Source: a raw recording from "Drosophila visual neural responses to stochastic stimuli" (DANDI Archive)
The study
The authors image neurons of the motion-detection circuit in the optic lobe of living fruit flies during visual stimulation. They alter ion channel expression in single cell types to ask how the timing of excitatory and inhibitory inputs sets the speed tuning of the direction-selective cells T4 (light edges) and T5 (dark edges).

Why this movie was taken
It is one recording of many, a genetic control going by its label (T4T5_GC6f_Mi1: Mi1 driver, no manipulation), from a female fly, for comparison with manipulated flies. T4 and T5 express GCaMP6f (brighter when calcium rises); two-photon, 930 nm. Left: fluorescence at one fixed contrast. Right: dF/F against each pixel's 25th percentile in the clip, -34.4% (black) to +331.8% (white), dim pixels damped. The clip covers the first 59.69 s (raw frames 1-780 of 12762), 4 averaged per frame, about 0.31 s each; times assume the stated 13 Hz (the series header's 3 Hz is taken to be an error). Smoothed 1 px, enlarged 2x. Apparently already motion-corrected, so black margins or jumps may appear; bleaching uncorrected. Stripes or uniform flicker are probably stray stimulus light. Stimulus identity and times, scale and orientation are not recorded; no structures are labelled.

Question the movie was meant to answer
Does calcium in T4 and T5 neurons change during the session in this control fly, and if so when and where?

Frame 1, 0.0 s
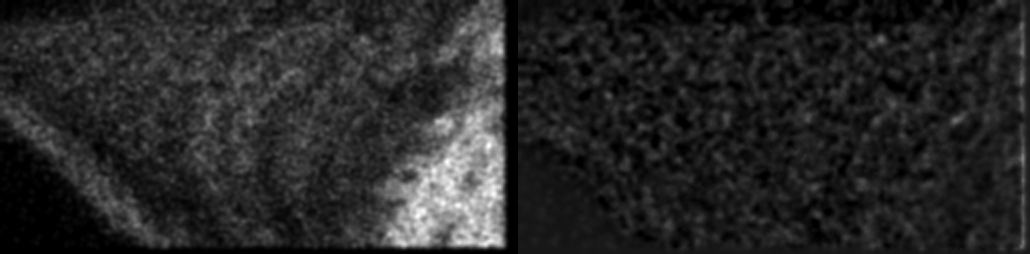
T4 and T5 neurons are the first strongly direction-selective cells in the fly's ON and OFF motion pathways. From other work, T4 dendrites in medulla layer 10 combine differently timed excitation and inhibition from cells such as Mi1, Tm3, Mi4, Mi9 and CT1, while T5 dendrites do the equivalent in lobula layer 1 with Tm inputs. Each cell then sends its axon to one of four lobula plate layers, one per cardinal direction. Motion in the preferred direction depolarises the cell, calcium enters, and GCaMP6f brightens. The study alters channels in single input types to shift this timing; here Mi1 should be intact, so the responses serve as the reference.

The broad, dim, faintly striated wedge is probably lobula plate neuropil filled with T4/T5 axon terminals. The bright mass with dark holes beside it may be packed cell bodies, and the thin oblique band on the opposite side may be a dendritic layer; neither is labelled. Brightness here partly reflects how much GCaMP6f is present, so the bright mass need not be the most active.

At the start, the neurons appear to sit near resting calcium: dF/F is low across the neuropil, and the close-up shows only fine grain consistent with photon noise, with no coherent group of terminals responding.

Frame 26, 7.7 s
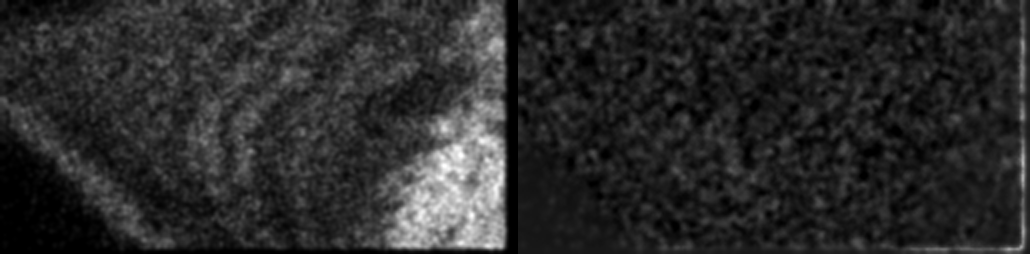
T4 and T5 show no clear calcium response over these 7.7 s: dF/F across the neuropil stays at the same fine grain, with no group of terminals rising together and staying up. The stimulus is not recorded, so this silence could mean a blank or static screen, motion too weak or in the wrong direction for these cells, or responses too small to see through the noise.

A small patch at the edge of the presumed cell-body mass brightens around 1.2 s and again at 5.2 s, then fades. It probably reflects tissue movement, because bright somata sliding across a steep border can mimic a calcium rise, and the image margin shifts at the same moments.

The curved, nested bands in the neuropil stand out better now, without a matching dF/F rise. They are probably layered T4/T5 arbors, consistent with lobula plate layers, seen more sharply as the brain settles or shifts slightly in depth.

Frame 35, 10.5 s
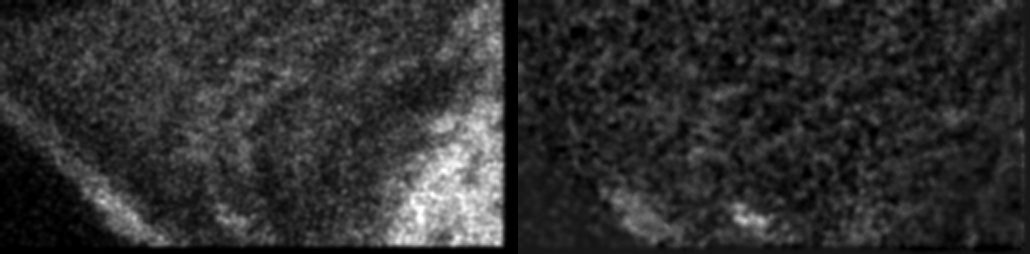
A small group of T4 and/or T5 cells now shows the first convincing calcium rise of the clip. It begins around 9.8 s at one end of the thin oblique band. By 10.5 s it covers more of that end, and a compact, fractionally stronger patch has appeared in the neuropil, roughly in line with one of the curved layers. Both sites also brighten in raw fluorescence while the rest of the band and most of the neuropil stay near baseline, which argues against tissue movement alone. A diffuse rise in the lower neuropil at 8.0 s lasts a single frame without a clear sideways shift, so its cause stays open.

The screen is probably getting brighter: from about 8.9 s a faint, even light grows everywhere, including beyond the band where there is no tissue, as stray stimulus light would. That favours T4, which responds to moving brightness increments, over T5, which prefers decrements (PMC5582866). Neighbouring columns would activate dendrites in the band and terminals in a matching part of one lobula plate layer; that pairing is inferred. The delay between sites is too long to be conduction, and more likely reflects stimulus progress or detection threshold.

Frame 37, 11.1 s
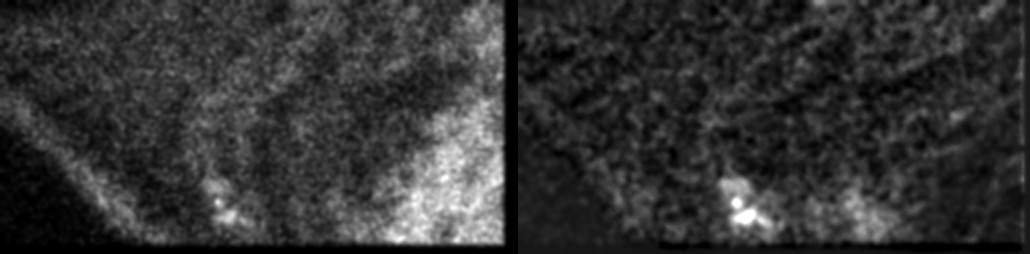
A small set of presumed T4/T5 axon terminals now responds strongly, probably through voltage-gated calcium entry during depolarisation. Between 10.5 and 10.8 s the neuropil patch jumps to the top of the dF/F scale. By 11.1 s it is still bright, with a discrete bouton-like spot and a weaker new zone extending along the presumed lobula plate layer. Neighbouring terminals are probably being recruited in turn, as expected if motion reaches adjacent columns of the retinotopic map, while most of the neuropil stays near baseline.

The end of the oblique band falls over the same interval to roughly half its peak, still above rest. If it is dendrite, its columns may already have lost their drive while calcium clears; the two sites may also belong to different cells.

A second group of terminals responds beside the presumed cell-body mass. Its signal appears at 10.8 s and about doubles by 11.1 s, level with the first group but nearer the mass, so a second layer is probably active. Slight displacement streaks the map at 11.1 s, but is too small to produce a rise this large and local.

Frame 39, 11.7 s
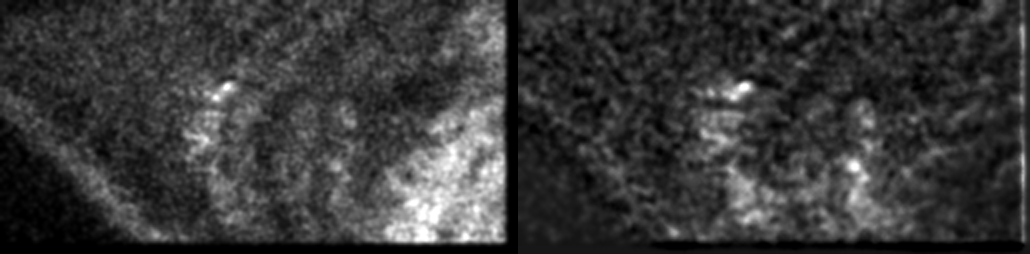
T4/T5 terminals are now responding in sequence along the presumed lobula plate layer, as expected if a moving feature sweeps across the retinotopic map. The first terminals stay bright at 11.4 s while a faint new zone appears farther along the layer. By 11.7 s they have faded to a moderate level, and a compact, bright group is active at the far end of that zone. The fade probably reflects calcium clearance and GCaMP6f decay once the drive has passed. This progression is far too slow for axonal conduction.

The second strip, nearer the cell-body mass, now resolves into spots that extend the same way and also brighten in raw fluorescence, although slight displacement continues. If the strips are different layers, two directional subtypes are active together, perhaps through mixed motion, imperfect selectivity or oblique motion; diagonal gratings are known to activate the terminal regions of both neighbouring cardinal directions (PMC5047565). The end of the oblique band keeps decaying but remains a little above rest, so the order so far is band first, then terminals.

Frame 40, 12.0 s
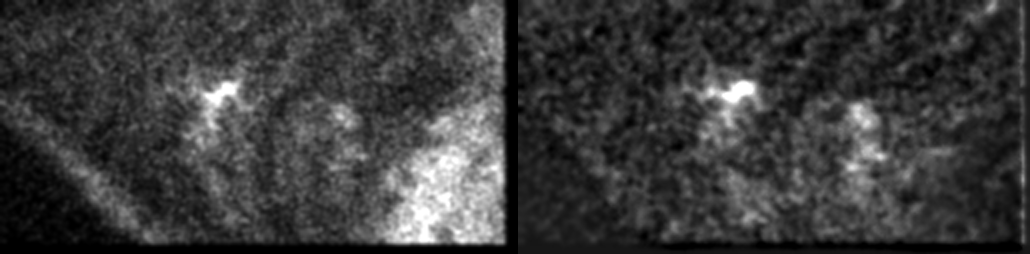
T4/T5 activity keeps advancing along both presumed lobula plate layers. In the first strip, the terminals at the far end brighten further and merge into a larger responding group, while those that fired earliest fade toward baseline. In the second strip, the bright bouton-like spot dims and terminals farther along the same direction rise, also in raw fluorescence.

This parallel advance strengthens the retinotopic reading: lobula plate layers are known to map visual space in register, so one moving feature could drive matching positions in both. The strips are unlikely to be T4 versus T5, since T4 and T5 cells with the same preferred direction share a layer.

The far group's growth probably reflects continued drive and recruitment of neighbouring terminals, because GCaMP6f rises faster than this interval. It reaches the top of the dF/F display, so its true peak is hidden. Slight tissue displacement may sharpen or shift individual spots, but would not explain opposite changes along each strip.

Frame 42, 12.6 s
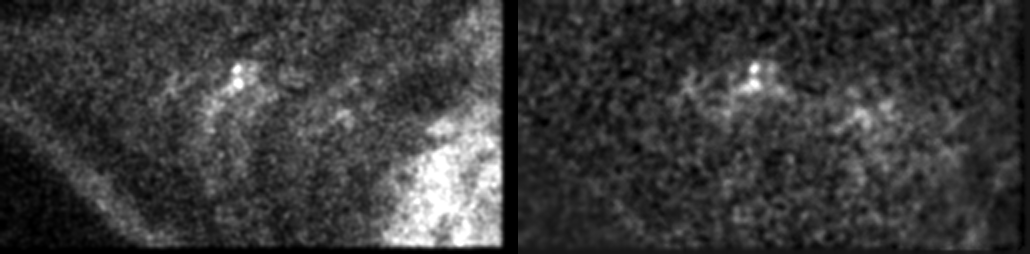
T4/T5 activity keeps moving along the first presumed lobula plate layer, but the response is now shrinking. At 12.3 s a new bouton-like spot lights up beyond the far group, while the merged group breaks into separate spots. By 12.6 s the group's trailing part has largely faded, leaving two compact spots at the leading end with weak signal around them. These are probably individual boutons or small clusters still being driven, or whose calcium is clearing last. Loss of most of the signal within about 0.6 s is plausible for calcium extrusion plus GCaMP6f decay once the drive has passed.

In the second strip, the trailing terminals also return toward baseline, leaving a weaker, patchy group at the front that has advanced only slightly. Fading from the trailing side in both strips supports one shared moving drive.

The presumed cell bodies are also brighter than at the start, by roughly 10-20% after allowing for the growing stray light. Small somatic calcium signals in the active cells could do this, but the tissue is slightly displaced here, so a change of depth is equally possible.

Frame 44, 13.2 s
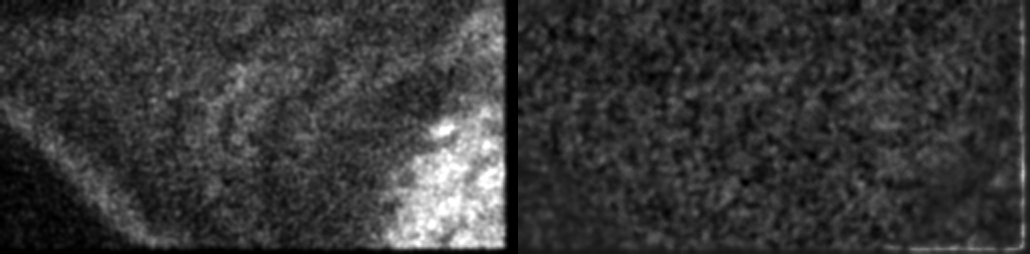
T4/T5 terminals have returned to near-resting calcium in both presumed lobula plate layers, ending the first response episode about 3.4 s after it began. The two leading boutons dim by 12.9 s to a moderate, diffuse patch, while the second strip keeps only weak remnants. By 13.2 s no responding group stands out from the grain in either strip.

The cells probably fall silent because the moving feature has left their receptive fields: the even light seen also outside the tissue stops growing at about this time, as it would once a bright edge had finished filling the screen. Without depolarising drive, voltage-gated calcium entry falls and calcium is cleared, and GCaMP6f decay is fast enough to follow. The nearly simultaneous end in both strips supports a shared drive.

The whole dF/F map stays slightly raised, by roughly 25%, including where there is no tissue. That is added light, not resting calcium, and should not be read as a lingering response.

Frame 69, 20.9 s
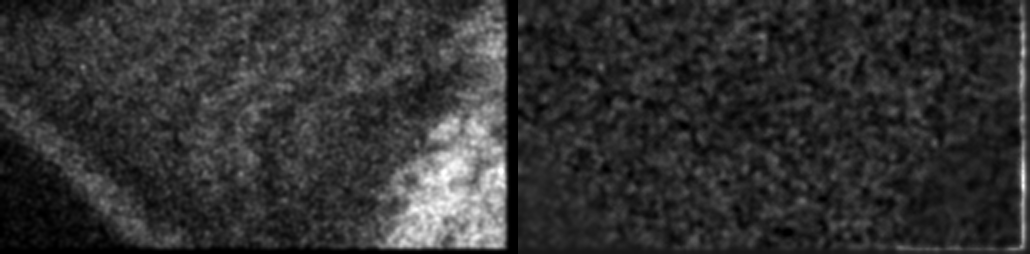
T4 and T5 stay near resting calcium for the 7.7 s after the first episode. dF/F is about 20-25% higher than before that episode across the strips, the rest of the neuropil and the oblique band alike, but it is raised as much beyond the band, where there is no tissue. The shift is therefore probably stray light from a screen that stays bright, not calcium, and on top of it no group of terminals brightens and persists. A response like the earlier 3.4 s sweep would have stood out, though a very brief or weak one could be missed.

The terminals show no lingering calcium or rebound, so the earlier activity needed ongoing drive. From other work, T4/T5 cells are fairly quiet without preferred-direction motion. Steady brightness alone evidently does not hold them active here, which fits cells that report moving edges rather than light level. The light only begins to slip slightly at the end of this interval.

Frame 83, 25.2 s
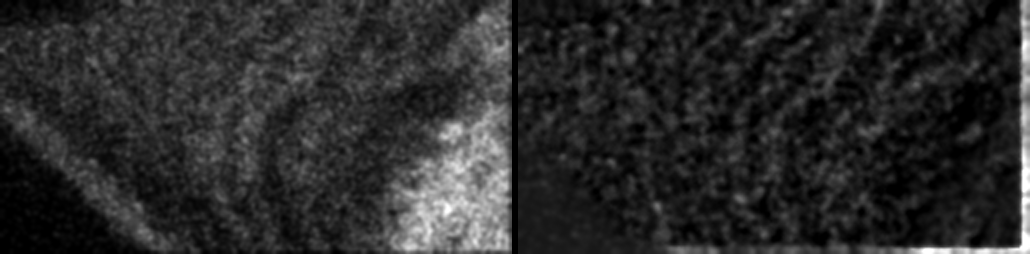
T4 and T5 give no strong response as the screen apparently darkens, though a weak one is likely. The even stray light falls from about 21 s and is nearly gone by 25.2 s, so dark edges, the preferred stimulus of T5, were probably crossing the screen. From 22.8 to 23.7 s a faint patch stands a little above the grain at the lower end of the second strip's territory, in four successive frames. It is several times weaker than the first episode there. Terminals of T5 cells with weak drive, or lying mostly outside this plane, would fit; the rest of the neuropil and the oblique band do not join in.

The brain also shifts now, which keeps that patch tentative. At 23.1 s and again at 25.2 s the nested bands look crisper and thin curved streaks follow them across the dF/F map, with darker strips beside them, and the image margin jumps. These streaks are displacement, not calcium entry, which should raise particular terminals and then decay. Brief movement by the fly could cause this, but its behaviour is not recorded.

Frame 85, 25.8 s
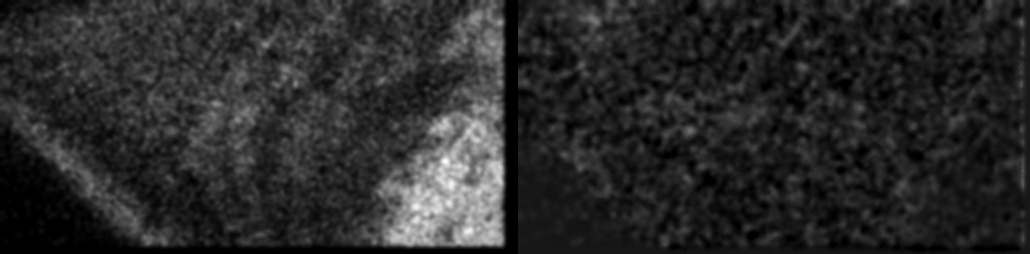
T4 and T5 still show no strong calcium response up to 25.8 s. At 25.5 s dF/F returns to an even grain, and the streaks that followed the nested bands are gone. Losing them all within about 0.3 s, as the image margin jumps, fits the brain moving back better than calcium being cleared from separate terminals. Stray light is back at its lowest level by 25.8 s, so the screen is probably dark again.

By 25.8 s the middle of the neuropil looks slightly brighter in both raw fluorescence and dF/F. It lies farther along the layers than the faint patch of 22.8-23.7 s, so it could be a weak continuation of a dark-edge response passing along the map. It is barely above the flicker, however. Faint dF/F edges appear at the same time along the oblique band and around the cell-body mass, so a small shift or depth change is equally possible. A real response should persist or grow in particular terminals.

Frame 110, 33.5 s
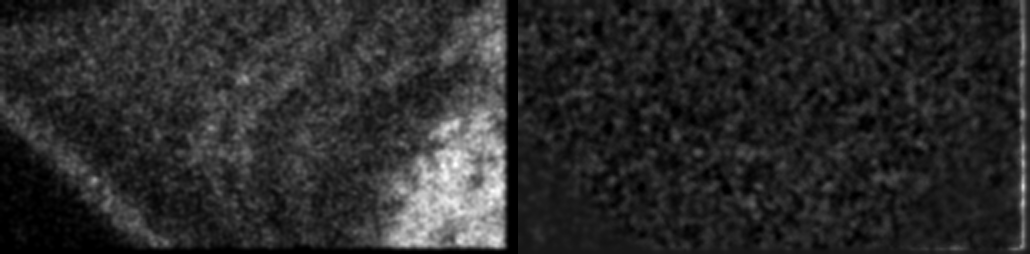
T4 and T5 stay near resting calcium for most of this interval, about 20 s after the first episode. The slight brightening in the middle of the neuropil does not vanish at once: it lingers weakly through 26.5 s, in parts of both layer territories, then is gone by about 27 s. Together with the fainter patch nearer the lower edge at 23 s, it may be the tail of a weak response to the darkening screen, travelling in the same sense as the first episode. It is close to the noise and the brain had just shifted, so I hold this loosely.

A faint patch near 28 s beside the cell-body mass comes with a dark rim along the mass and a shift of the image margin, so displacement is likelier there.

Stray light stays at its floor until about 33 s, as for a dark, unchanging screen, so the silence probably means that the cells lack motion drive. The light begins to creep up again by 33.2-33.5 s, before any terminal responds.

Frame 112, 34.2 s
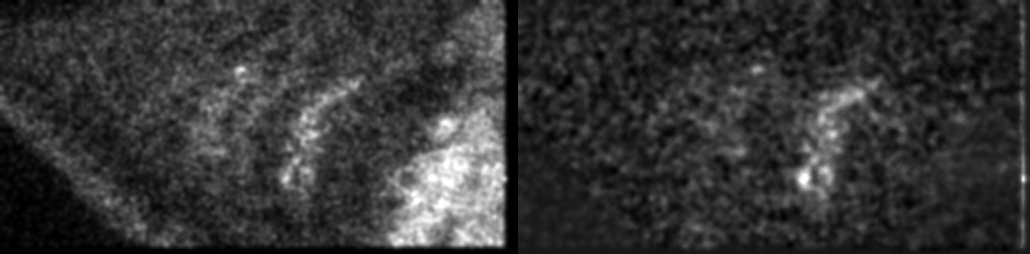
T4/T5 terminals are responding again after about 20 s of rest, now along a continuous curved strip that probably follows one lobula plate layer. Calcium first rises at 33.8 s as weak, diffuse patches, strongest at one end of the strip. By 34.2 s most of its length is active in both dF/F and raw fluorescence, with bouton-like spots brightest at that same end. Stray light has been rising for about a second, so the screen is probably brightening again, as it was in the first episode.

The strip lies between the two that were active in the first episode, so it is probably a different layer and a different directional subtype. If so, the bright feature now moves in another direction. Unlike the first episode's slow advance, many terminals rise within about 0.6 s; a long edge lying along the strip, or faster motion, could drive many columns this closely together, though 0.31 s frames may hide a quick sweep. The neighbouring layer toward the oblique band shows only a small spot and faint signal, so one subtype probably dominates.

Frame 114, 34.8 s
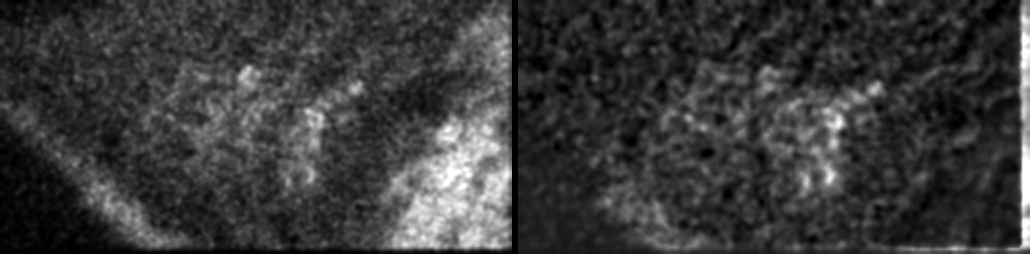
T4/T5 terminals keep responding for a third successive frame, so the curved strip reflects sustained calcium entry rather than a passing shift. Its balance changes only a little along the layer: the end that was brightest eases from 34.2 s, while boutons at the bend and the opposite tip peak at 34.5 s, also in raw fluorescence. By 34.8 s the strip is patchier. Neighbouring columns are being driven almost together, with a lag of about one frame.

The response also spreads across the neuropil toward the oblique band. A bouton-like spot there peaks at 34.5 s, and weak, diffuse activity extends around it and beside the strip by 34.8 s. More than one layer is therefore active, though the curved strip remains strongest; mixed motion or imperfect selectivity could explain this.

One end of the oblique band starts to rise at 34.5 s and doubles by 34.8 s, probably through dendritic calcium. Curved streaks near the cell-body mass show some displacement at 34.8 s, but the rise is large and confined to that end.

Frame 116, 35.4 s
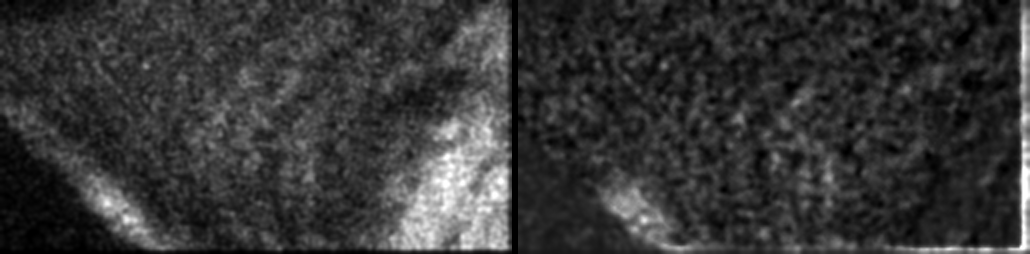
T4/T5 terminals are falling back toward resting calcium while one end of the oblique band becomes the most active site. The curved strip dims sharply by 35.1 s, and by 35.4 s it keeps only weak spots near its lower end; the spread toward the band fades too. Loss of drive, calcium clearance and GCaMP6f decay could act this fast, although slight displacement may exaggerate the drop.

The band's rise is real calcium entry: it strengthens by 35.1 s and peaks at 35.4 s, across the band's width and in raw fluorescence, while the rest of the band stays near baseline. If this is a dendritic layer, neighbouring columns there are probably receiving excitation.

In the first episode the band rose before the terminals; here it peaks as they fade. The order is thus reversed, and the last terminal signal lies toward the neuropil's lower end, where the first episode began. A feature crossing the same part of the map in roughly the opposite sense would do this, with band and strip cells viewing different places.

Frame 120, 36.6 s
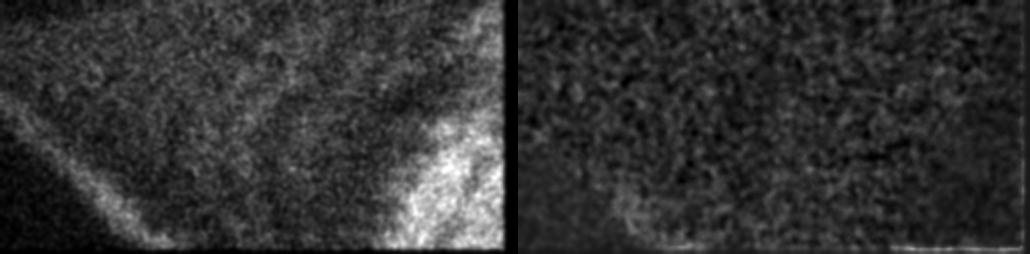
The presumed dendrites at the end of the oblique band are returning to resting calcium, closing the second response episode. Their signal holds at 35.7 s, becomes patchy and weaker by 36.0 and 36.3 s, and leaves only a faint trace at 36.6 s, with raw fluorescence falling too. This decline over about 0.9 s fits excitatory drive ending, then calcium clearance and GCaMP6f decay. The active stretch fades in place rather than advancing along the band, so no sweep across further columns is visible here.

Terminals do not go silent before the band: weak signal remains at the curved strip's lower end and in the neighbouring lower neuropil through 35.7-36.0 s, while the upper strip is at rest. Late activity in the band and lower neuropil together suits a feature reaching that side of the map last. The signal there is weak, so the band cells' own terminals may lie mostly outside this plane.

The image margin still shifts, but the band stays recognisable, so displacement alone is unlikely to explain the graded dimming. The episode lasted roughly 2.8 s, close to the first one's 3.4 s; similar stimulus durations are possible.

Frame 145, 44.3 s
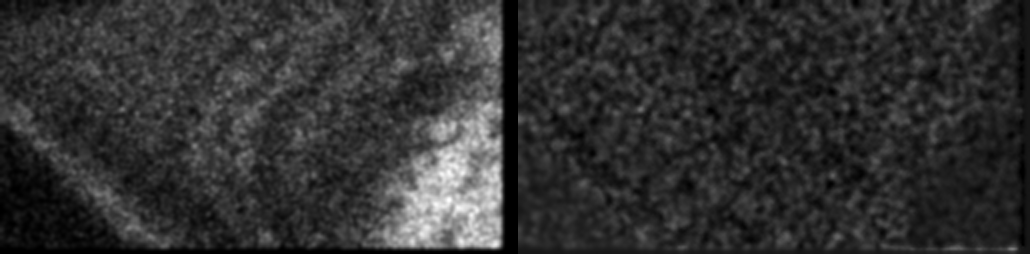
T4 and T5 are back at resting calcium and stay there for the 7.7 s after the second episode. The last trace in the presumed dendrites at the end of the oblique band is gone by about 38 s, which completes the decay. After that no group of terminals in the curved strip or elsewhere rises and persists, though a very brief or weak response could be missed.

dF/F is again about 20-25% higher everywhere, and equally so beyond the band where there is no tissue. As after the first episode, this is probably stray light from a screen that has turned bright and stays so; the light reaches its plateau by about 37.5 s, soon after the cells fall silent, and holds to 44.3 s. The cells therefore respond while the light changes and not to the steady bright screen, and show no lingering calcium or rebound. Both dendrites and terminals probably need ongoing excitation from moving edges. Two brief episodes, each during a rise in light, fit repeated stimulation better than spontaneous activity.

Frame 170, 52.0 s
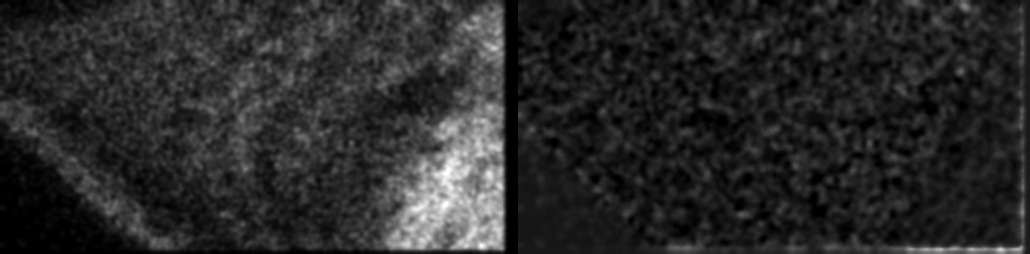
T4 and T5 probably respond weakly as the screen darkens again, then rest to 52.0 s. The even stray light falls from about 45.5 s to its floor near 49.5 s. As it falls, faint signal appears near the bend of the curved strip at 45.8 s, holds in the strip's lower part from 46.5 to 47.7 s, and reaches a small spot at the neuropil's lower edge, near the cell-body mass, at 48.0 s. It reaches only about a quarter of the strength seen in this strip in the second episode, but it persists over several frames and moves in order along the layer, which neither noise nor a simple shift would readily do. The oblique band stays silent.

This suits T5 terminals, which prefer dark edges, driven weakly or lying mostly outside this plane. The direction, toward the lower edge, resembles the late part of the second episode, as if a dark edge followed the earlier bright one. At 48.3-48.6 s two sites near the upper edge also brighten briefly. Their cause is less clear, because the image margin has shifted. From 49.5 to 52.0 s no terminals respond.

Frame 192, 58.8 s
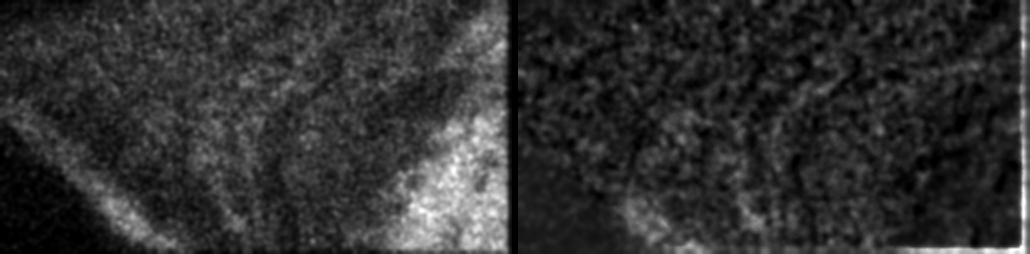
T4/T5 terminals pulse repeatedly while the screen still seems dark, and then a larger response starts in the presumed dendrites. Compact groups at two sites near the neuropil's upper edge brighten together at 53.2-53.5, 55.1-55.4 and 56.9-57.2 s, about 1.8 s apart, falling to baseline between. Raw fluorescence rises too, while the nearby neuropil barely changes. The sites lie roughly where the two strips of the first episode would continue, so matching columns in two layers may share one drive. The image margin moves slightly with each pulse, but similar positions at quiet times bring no such signal, so calcium entry is likelier than displacement. Stray light is flat until about 57 s; small moving features, eye or body movement, or internal activity could be the cause.

Stray light then climbs, and the same end of the oblique band that was active in the second episode rises from 58.2-58.5 s and is bright at 58.8 s, when a spot and weak diffuse signal appear in the lower neuropil. This is probably renewed excitation by a brightening screen; streaks along the nested bands show that displacement may add to it.

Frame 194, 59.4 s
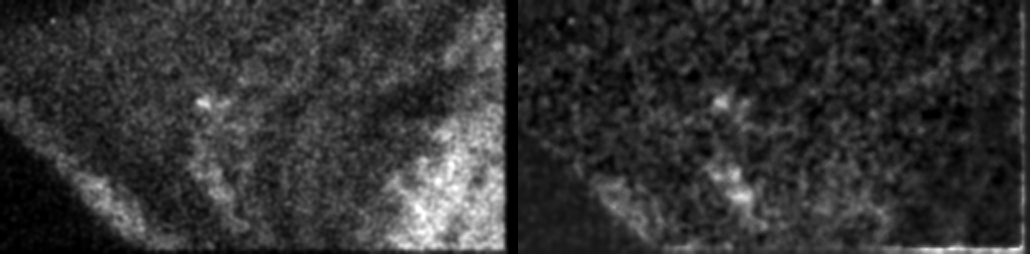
T4/T5 terminals are now clearly responding, so the third episode is real: calcium builds over three frames in the lower neuropil, on the oblique band's side. The weak spot at 58.8 s strengthens by 59.1 s. By 59.4 s several bouton-like spots are active along the presumed layer, with a separate bright one farther from the lower edge. Raw fluorescence rises with them, so displacement alone is unlikely. Drive is probably recruiting neighbouring columns in turn, although the gap between spots suggests only some terminals are driven or in focus. Signal near the cell-body mass is also growing, so a second layer is probably joining.

The presumed dendrites in the band stay moderately active meanwhile. Band first, then terminals from the lower edge, is the order of the first episode and the reverse of the second.

Clear episodes began near 9.8, 33.8 and 58.2-58.5 s, each about a second after stray light began to rise. That ties them to a stimulus repeating about every 24-25 s, with a brightening screen as the trigger. T4 is therefore the likelier responder, though this light shows neither pattern nor direction.

